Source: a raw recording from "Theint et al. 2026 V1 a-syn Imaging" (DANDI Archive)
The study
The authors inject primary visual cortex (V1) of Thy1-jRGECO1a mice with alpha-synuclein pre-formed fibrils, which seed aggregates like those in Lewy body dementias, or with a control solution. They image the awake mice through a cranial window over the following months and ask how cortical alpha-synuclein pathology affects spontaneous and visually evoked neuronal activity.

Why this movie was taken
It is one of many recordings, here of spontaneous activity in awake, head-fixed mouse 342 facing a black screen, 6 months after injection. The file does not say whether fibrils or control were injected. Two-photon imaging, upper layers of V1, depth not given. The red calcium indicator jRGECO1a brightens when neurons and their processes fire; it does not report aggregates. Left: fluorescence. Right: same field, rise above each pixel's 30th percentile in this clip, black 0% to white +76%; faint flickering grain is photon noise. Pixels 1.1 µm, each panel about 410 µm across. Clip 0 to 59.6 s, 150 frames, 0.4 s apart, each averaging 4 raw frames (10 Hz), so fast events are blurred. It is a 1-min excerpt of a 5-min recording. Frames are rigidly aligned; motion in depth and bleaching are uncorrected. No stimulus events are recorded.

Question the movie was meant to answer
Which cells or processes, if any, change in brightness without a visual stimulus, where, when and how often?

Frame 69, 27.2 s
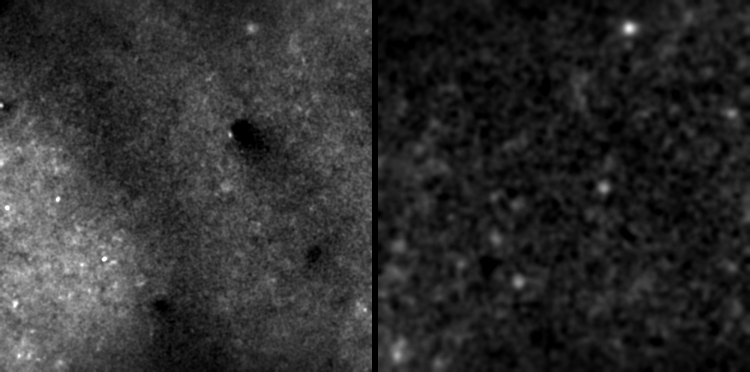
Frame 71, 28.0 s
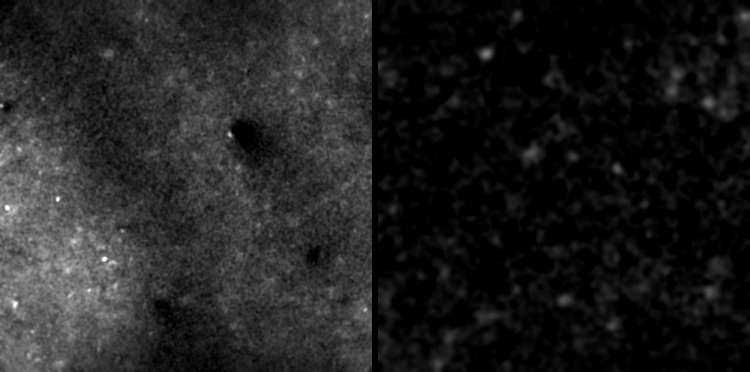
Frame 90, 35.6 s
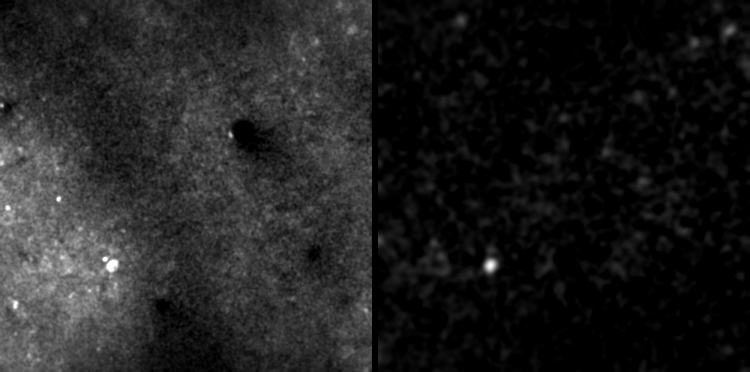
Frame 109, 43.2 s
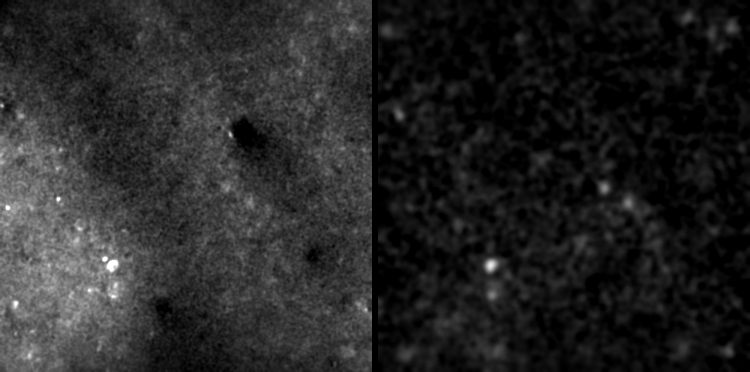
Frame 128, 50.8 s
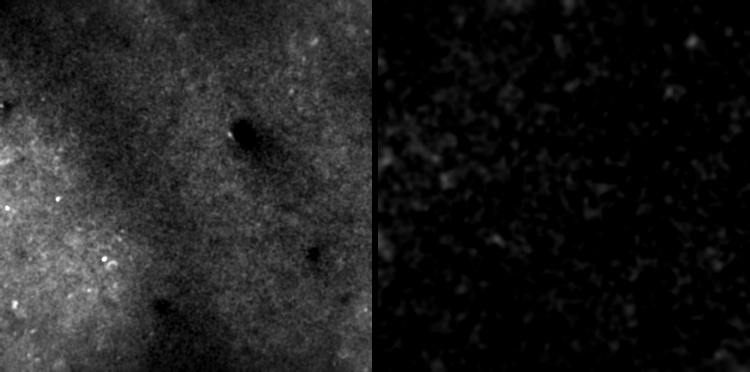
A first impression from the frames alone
Neuropil builds over several frames but switches off within one, the reverse of calcium indicator kinetics. Seen: the haze climbs from 26.4 s and falls about 6% by 28.0 s. It climbs from about 58 s to 59.2 s and falls about 9% by 59.6 s. Near 47.2 s it drops about 7% in one step after fluctuating. Known: a calcium indicator normally rises fast and decays more slowly, as the cluster neuron does here. Inference: either input to many fine processes builds gradually and is then cut off together (an off-transition), or part of the haze signal is not calcium (axial motion, blood absorption). Puncta keeping their contrast at 47.2 s argue against dimmer illumination. The 6.8 to 7.6 s rise ebbs in steps, so the pattern is not universal.

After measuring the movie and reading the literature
Brain haze: a few fast falls, no rule
The background glow of fine nerve fibres in one mouse's visual cortex fell sharply a few times in a minute, but glow peaks in six recordings rose as fast as they fell (the fall was the faster side at 42 of 87), and this mouse line's calcium sensor is known to fade fast enough that such falls do not contradict it.

Untested first: nothing here proves that the haze is calcium or why it falls. There is no calcium-insensitive channel and no record of running, pupil or field potential, and the asymmetry tests have little power against a handful of events.

The haze is the summed glow of countless fine axons and dendrites. Two of the reader's three events are real one-frame falls: 6.4% at 28.0 s and 9.2% at 59.6 s after multi-frame climbs. The third, at 47.2 s, takes two frames and starts at the lower right.

The general rule fails. At 16 peaks in this movie the fall beats the rise 9 times; in six movies, 42 of 87. None of the five other recordings has significant fast-fall skew, and one goes significantly the other way. What speaks for the reader is local: in this clip steps of at least 5% are five falls and one rise, and its skew is -0.49 (p about 0.012; 0.14 without the last two frames). The gratings movie has a borderline excess of such events at one of two thresholds.

The premise of a slow sensor is weak for this line: published half-decay is 110-180 ms in Thy1-jRGECO1a V1, against 390 ms with virus. About 8-21% then survives 0.4 s. In symmetric simulations matched to the haze, falls of 7 points are common, but the final 10-point fall is not (P 0.01-0.05). Both one-frame falls undershoot the earlier level, so indicator decay of the preceding rise alone does not account for them.

Could imaging produce it? Over the clip 52 stable puncta do not follow the haze (slope -0.10, limits -0.36 to 0.18; frame differences up to 0.44), while injected gain is recovered and defocus dims them 33%. At 47.2 s they rise slightly as the haze falls. At 28.0 and 59.6 s they are too noisy to decide. In one same-mouse movie puncta are uninformative; in two others their slopes are slightly negative, unexplained. Fine texture follows the mean partly (0.54), which calcium or partial gain could give.

Could processing produce it? Averaging four frames is time-symmetric: it hides steps shorter than 0.4 s but cannot create one-sided asymmetry. These measures use the fluorescence panel, so the 30th-percentile baseline is not involved. The excerpt matters: its last step carries much of the skew and nothing after 59.6 s is seen. There is no projection in depth, but axial motion is uncorrected.

The nearest paper opened, PMC5519560, already reports coherent stimulus-independent V1 neuropil fluctuation. What may be new is two staggered fast falls in one clip. The source paper could not be opened. I score it low.

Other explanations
1. Rare true off-transitions (build-up, then joint cut-off): about 15%. For: the 5-to-1 excess of large falls, the undershoots, the low plateau 47.2-48.4 s; low power against rare events. Against: no repeat across 5 movies; 2 of the 3 events are regionally staggered.
2. Illumination, detector gain or blood absorption: about 8%. For: first component near-uniform (59% of block variance); fine texture follows the mean with slope 0.54 here and 0.32-0.84 elsewhere; frame-difference puncta slopes reach upper limits of 0.44 and 0.60, so a part share is not excluded. At 28.0 s (puncta -4.6 +/- 3.8%, haze -6.5%) and 59.6 s (-1.6 +/- 5.3%; the 20 steadiest -9.6 +/- 6.3%; haze -8.4%) puncta cannot decide; only at 47.2 s do they (+4.6 +/- 3.3%, or +8.0 +/- 3.8%, haze -9.2%). In 342 6m b puncta slopes are 0.70-0.92 with wide limits, compatible with gain. Against: whole-clip slopes exclude 1 in 5 of 6 movies; fronts. GFP occlusion at locomotion onset averages about 1%.
3. Axial or lateral motion: about 7%. For: axial motion uncorrected; puncta slopes in 323 and 1019 are slightly negative (-0.34, -0.44; -0.16, -0.29), unexplained, perhaps local background or focus. Against: lateral shift at most 0.5 px, unrelated to haze; defocus lowers puncta 33% in a control, not seen at 47.2 s.
4. Photon noise: excluded, mean of 138,000 pixels with spatial structure.

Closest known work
Nearest, PMC5519560 (passages read): mouse V1 neuropil calcium fluctuates coherently over at least 200 um, independent of stimulus, also awake. Same phenomenon; different indicators, grating stimuli; the passages read compare no rise and fall speeds. Left as new: at most the few fast falls and two staggered fronts in one clip.
PMC6181368 (passages read): Thy1-jRGECO1a, V1, half-decay 110-180 ms against 390 ms with AAV; lysosomal accumulation. Same mouse type and area; anaesthetised, cells not neuropil.
PMC4846379 (passages read): jRGECO1a with AAV in V1, half-decay 390 +/- 20 ms.
PMC12119086 (passages read): GFP occlusion signals in V1, about 1% at locomotion onset.
PMC8643497, PMC8632658, PMC4712264: search openings only, not opened; leads.

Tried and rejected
A check stopped on a numerical error after two movies; replaced by checks. A check was a syntax error. Fine-texture gain lies between its controls (haze 0.01, gain 1.01) and was judged ambiguous because texture itself carries calcium. Block lags: only zero-lag peaks at 0.4 s, so fronts are single-frame readings. Cell transients are a poor kinetic yardstick: a median 33% remains one frame after the peak, 27% is present one frame before. My first simulations did not match the haze autocorrelation; matched ones make the final fall rarer.

